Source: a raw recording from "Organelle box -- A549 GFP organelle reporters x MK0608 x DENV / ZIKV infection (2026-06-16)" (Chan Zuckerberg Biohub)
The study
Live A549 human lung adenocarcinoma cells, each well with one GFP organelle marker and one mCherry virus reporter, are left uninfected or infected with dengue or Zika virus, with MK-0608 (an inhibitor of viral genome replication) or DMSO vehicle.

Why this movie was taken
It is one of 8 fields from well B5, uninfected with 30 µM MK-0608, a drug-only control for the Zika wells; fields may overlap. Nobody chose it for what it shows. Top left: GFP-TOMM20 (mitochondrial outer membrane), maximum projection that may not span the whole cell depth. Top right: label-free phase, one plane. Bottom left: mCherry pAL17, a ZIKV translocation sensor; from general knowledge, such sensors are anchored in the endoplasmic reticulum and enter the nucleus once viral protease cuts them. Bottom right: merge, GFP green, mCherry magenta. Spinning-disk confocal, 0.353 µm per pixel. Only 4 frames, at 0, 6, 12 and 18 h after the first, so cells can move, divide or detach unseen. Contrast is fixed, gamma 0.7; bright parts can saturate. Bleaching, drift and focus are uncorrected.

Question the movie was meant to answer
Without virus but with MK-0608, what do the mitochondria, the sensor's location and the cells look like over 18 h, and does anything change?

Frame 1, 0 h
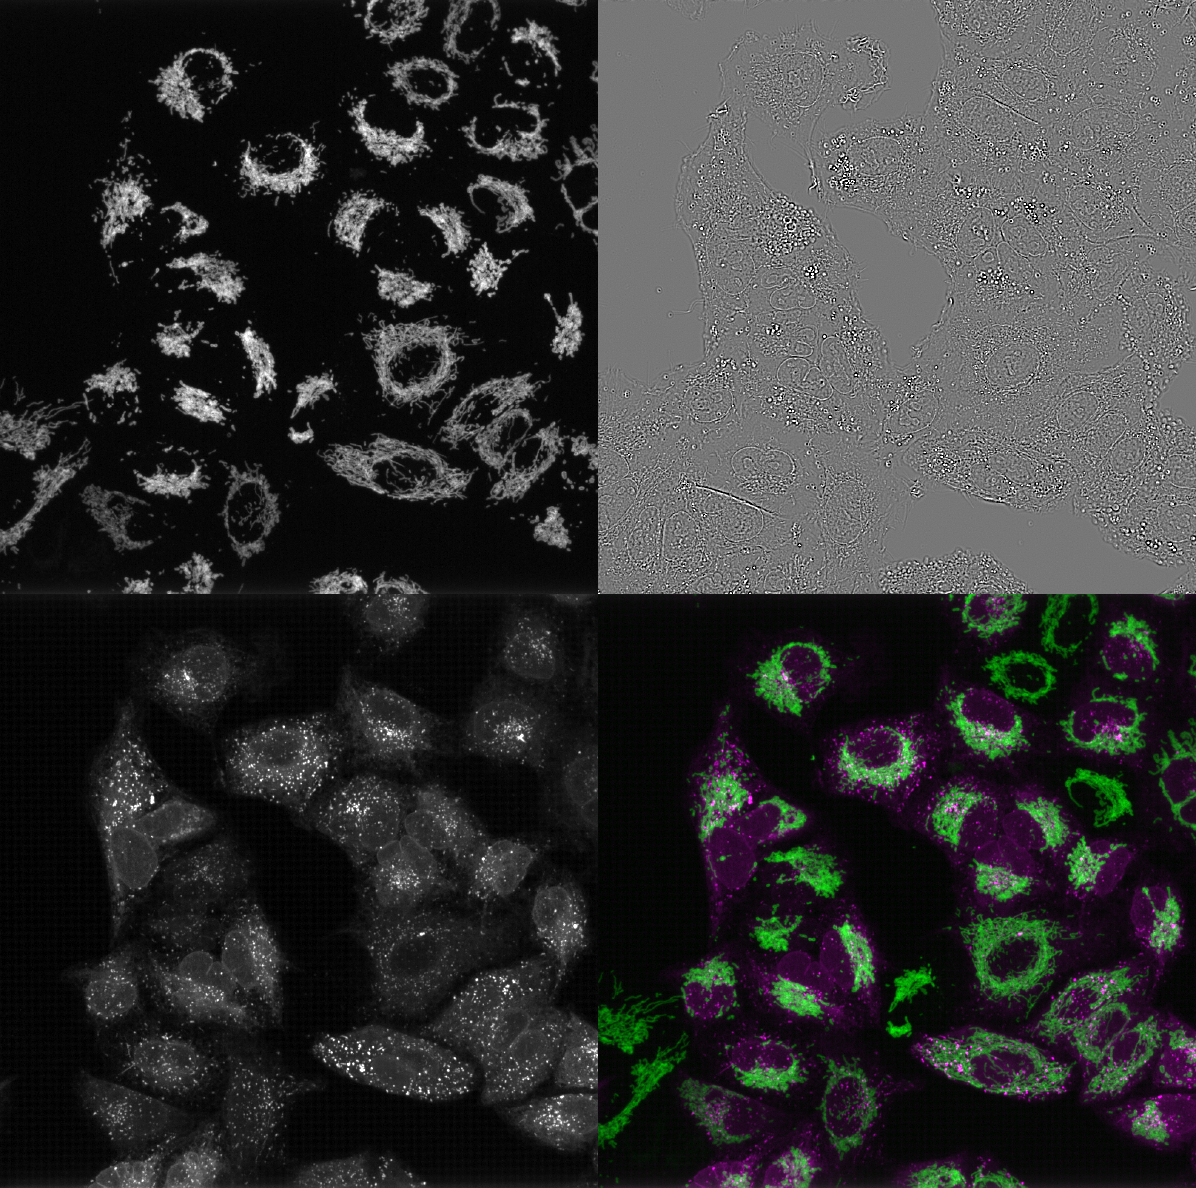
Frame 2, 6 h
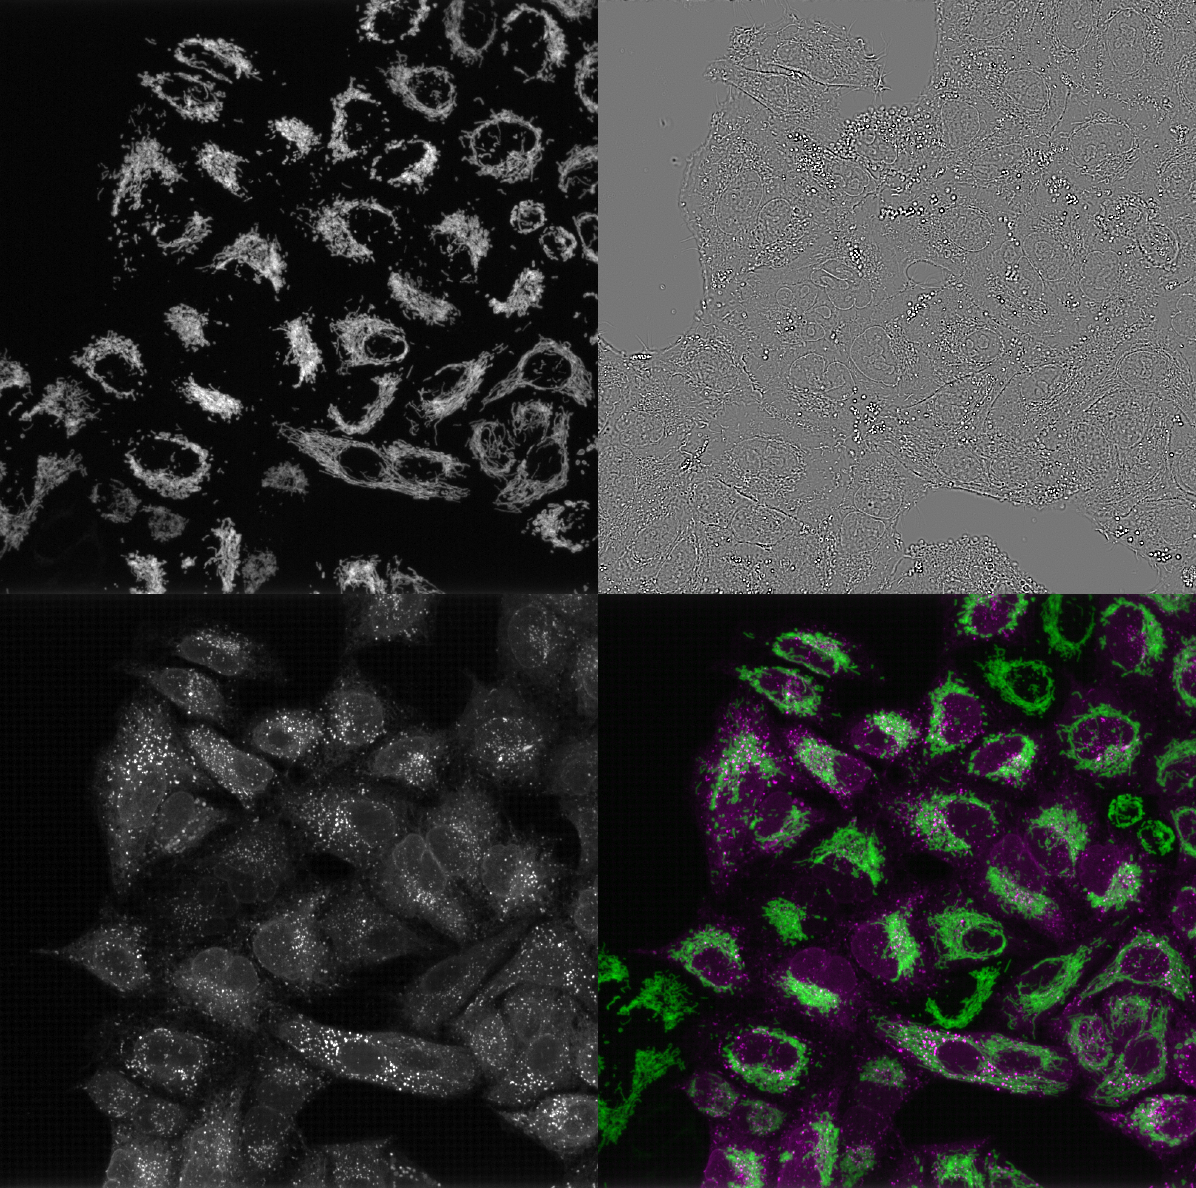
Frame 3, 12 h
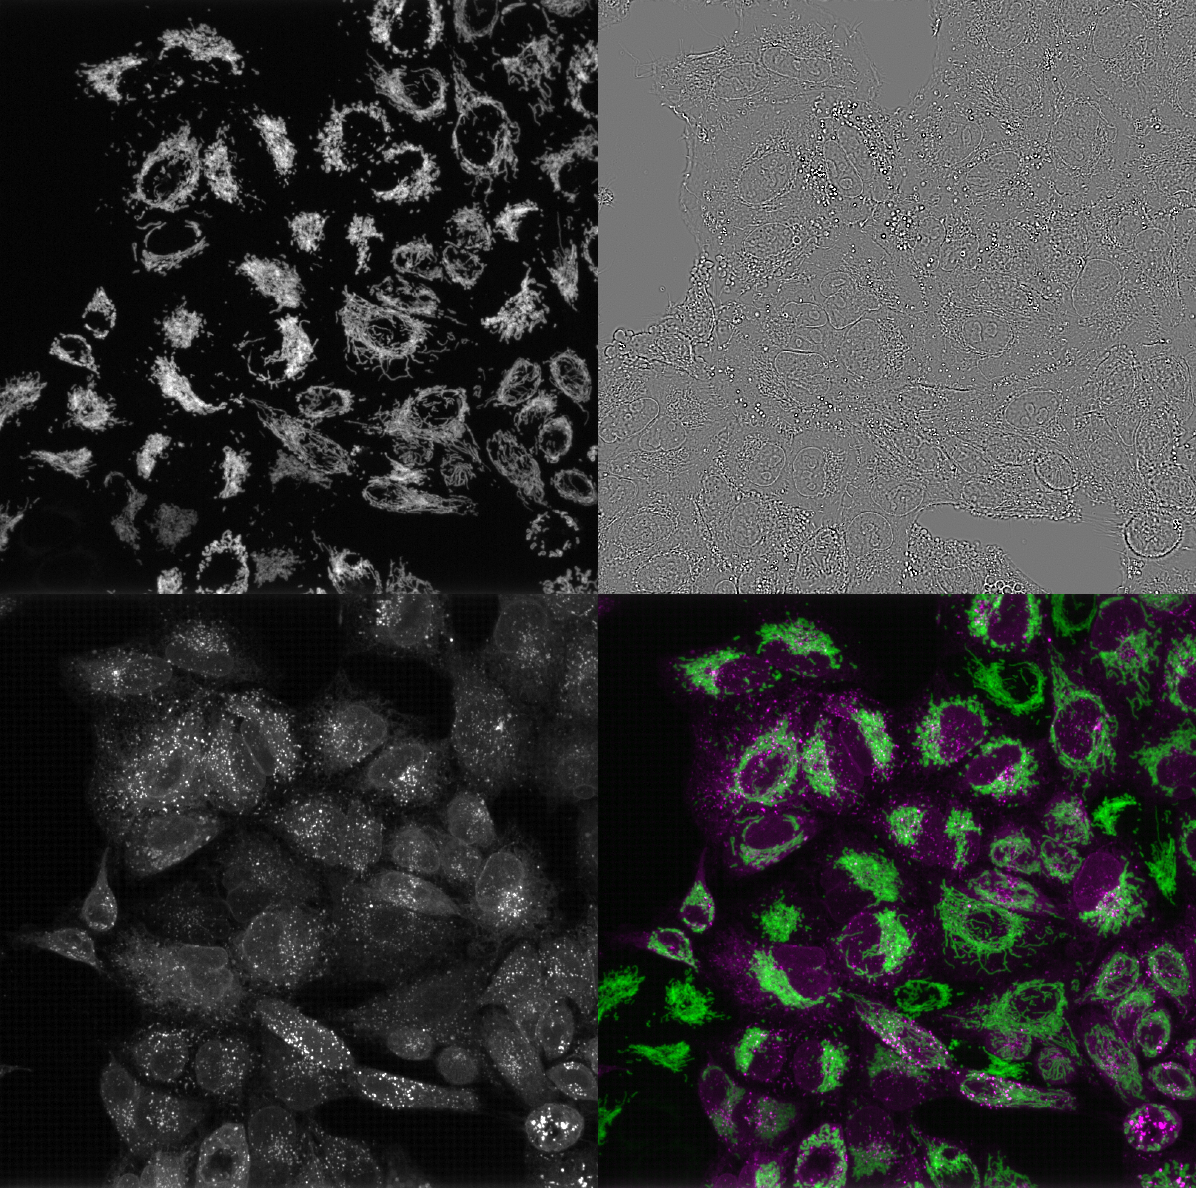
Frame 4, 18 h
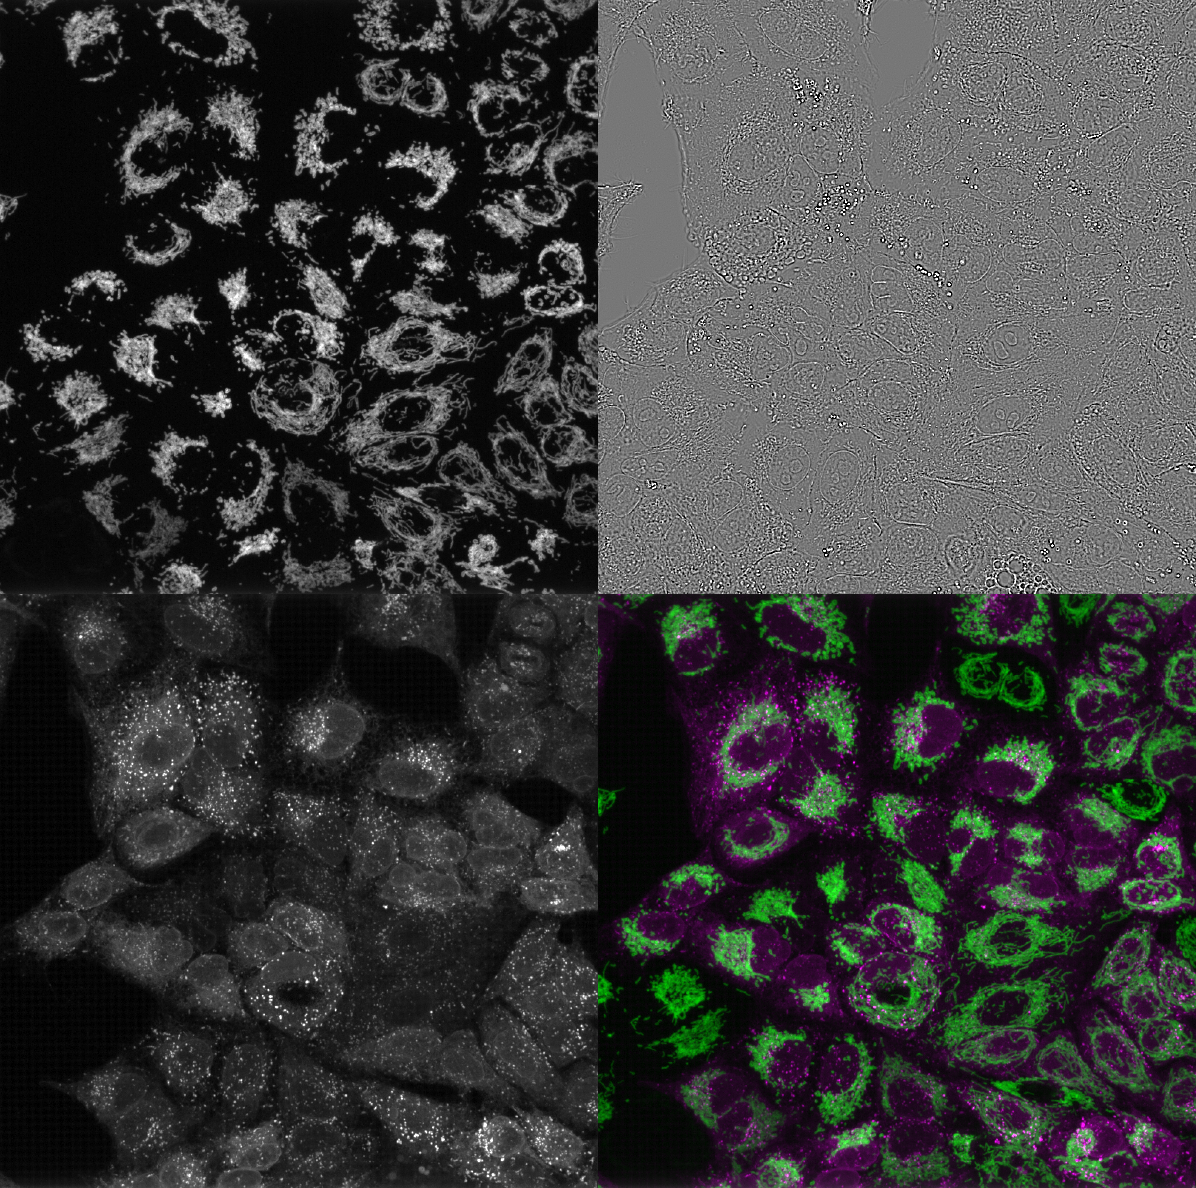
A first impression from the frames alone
Possible cell-in-cell or stacked-cell event: a core with its own mitochondria and almost no sensor lies within a sensor-bright, puncta-rich cell. At 18 h the core is far darker in the sensor channel than ordinary nuclei in this field, yet it has dense TOMM20 mitochondria, which a nucleus or an empty vacuole would not have. The surrounding cell's mitochondria run in concentric arcs around it, and a smooth nucleus-like crescent lies to one side. A compact sensor-poor cell with a mitochondrial ring lay close by at 12 h, so differing sensor expression acts as a natural lineage tag. Sensor-poor mitochondria are also seen near this place at 0 h (small pieces in the central gap) and at 6 h (a crescent), so one sensor-poor cell may have been present throughout, though 6 h gaps make that lineage a guess. Entosis is known in epithelial tumour cells and typically pushes the host nucleus into a crescent. A cell lying over or under its neighbour would look similar in a projection. The timing also coincides with the sheet becoming crowded.

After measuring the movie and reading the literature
One lung cancer cell encircled by its neighbour
In one uninfected, drug-treated field, one lung cancer cell that lacks the red sensor seems to end up surrounded on all sides by a single red neighbour whose nucleus lies pushed to one edge; it looks like one cell entering or being wrapped by another, but the flat images cannot show whether it is fully inside.

What cannot be settled comes first: whether this cell is truly inside its neighbour needs z-sections and a membrane marker, which these panels lack.

What is seen, once. Of 260 sensor-dark holes in 23 frames of six movies, one is ringed by a single cell and holds mitochondria. At 18 h a rounded, puncta-rich cell surrounds a dark core of about 16 by 8 µm. Linearised sensor is 3.6 in the core, 22-31 in the host and 0.9 in empty gap. A mitochondrial arc lines the core's right and lower rim and threads cross it, though 'dense' overstates its sparse middle. A round phase outline surrounds it and a nucleus-like crescent lies to one side.

The first reader missed a look-alike. Rounded, mitotic-looking cells also have sensor-dark centres, presumably chromosomes. In three measured, ratios were 0.17-0.25 against 0.09 here, and no mitochondria lay in the dark zone (GFP 9-10, against 54). The core is probably not the host's chromosomes.

The history fits, by inference. A sensor-negative cell lies nearby at 0 and 6 h; at 12 h there are two, on either side of a bright elongated cell. At 18 h one is a ribbon in a cleft, and the core is the only nearby candidate for the other. Such clusters seldom vanish: 3 of 63 interior ones lacked a counterpart within 80 px after 6 h at a strict threshold, two of them this pair, and 2 of 64 at a looser one, including this cell. One becoming two could be division or arrival.

Measurements against it: sensor in edge mitochondria (15) is little below that beside ordinary holes (18.8 and 21.4), so it is weak evidence of separate identity; the strict threshold loses the ribbon cell.

Could projection make this? Partly. GFP is a maximum projection, so mitochondria from different depths merge, and could overlie the core. For the sensor, an unbroken host layer within the projected depth should light the core; about 10% remains. That argues against plain overlay and thick full enclosure, but the panel's depth is unknown. Annular wrapping and partial or complete invagination stay open; no vacuole is resolved.

The record has no paper. Entosis of adherent cells around mitosis is established (PMC5505699) and crescent host nuclei are a recognised sign (PMC10907354). Mackay et al. found no evident engulfment in A549 (PMC6076230). What is left as new is one unproven candidate in that line. It is a reason to open the archived 3D stack, not a finding about the drug or about A549 in general.

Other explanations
(1) Annular wrap or cell nested in a dimple, about 32%: explains the dark core; inseparable without z. (2) Plain overlay, about 8%: a bright layer within the projected depth should light the core. Puncta over nuclei suggest the sensor panel includes some depth, but the mitotic-looking dark centres suggest it may not span the cell, so not excluded. (3) Host in mitosis, chromosomes excluding sensor, about 5%: a real look-alike (3 cells, ratios 0.17-0.25), but those have no mitochondria in the dark zone and smaller zones, 27-39 against 99 µm². (4) Vacuole, gap in the host, or host's own nucleus, about 8%: mitochondrial threads cross the core and a separate crescent is present, but there is no DNA stain, and host mitochondria overlying a hole could contribute. (5) Display, bleaching or focus, about 2%: fixed contrast, negligible saturation, neighbours normal.

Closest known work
Nearest: PMC6076230 (Mackay 2018, passages opened). Same: fluorescently distinguishable cells reveal engulfment; cell-in-cell is common in lung adenocarcinoma and promoted by mutant p53. Differs: they report engulfment NOT evident in A549 (wild-type p53). PMC5505699 (Durgan 2017, passages opened). Same: entosis in adherent cells, during or shortly after mitosis. Differs: continuous imaging, other lines, membrane and DNA evidence. PMC10907354 (review, passages opened): crescent outer nucleus and large entotic vacuole; only the crescent is seen here. PMC9102690 (review, passages opened): triggers; nothing on A549 in the passages returned. PMC7563411 (abstract only): same diagnostic features. Left as new: at most one unproven candidate in A549.

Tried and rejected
Mitotic look-alike: rejected on mitochondria in 3 cells. Sensor level of edge mitochondria: weak, because ordinary holes give 18.8 and 21.4 against 15. Sensor-panel projection: puncta over nuclei point one way, dark mitotic centres the other; unresolved. Strict-threshold lineage: misses the lower 18 h cell. Other ring-and-mitochondria hits: multi-cell junctions. Sensor-negative clusters are common, 3-14 per frame, so absence elsewhere is not for want of tagged cells. Rate by drug: not measured, one event.

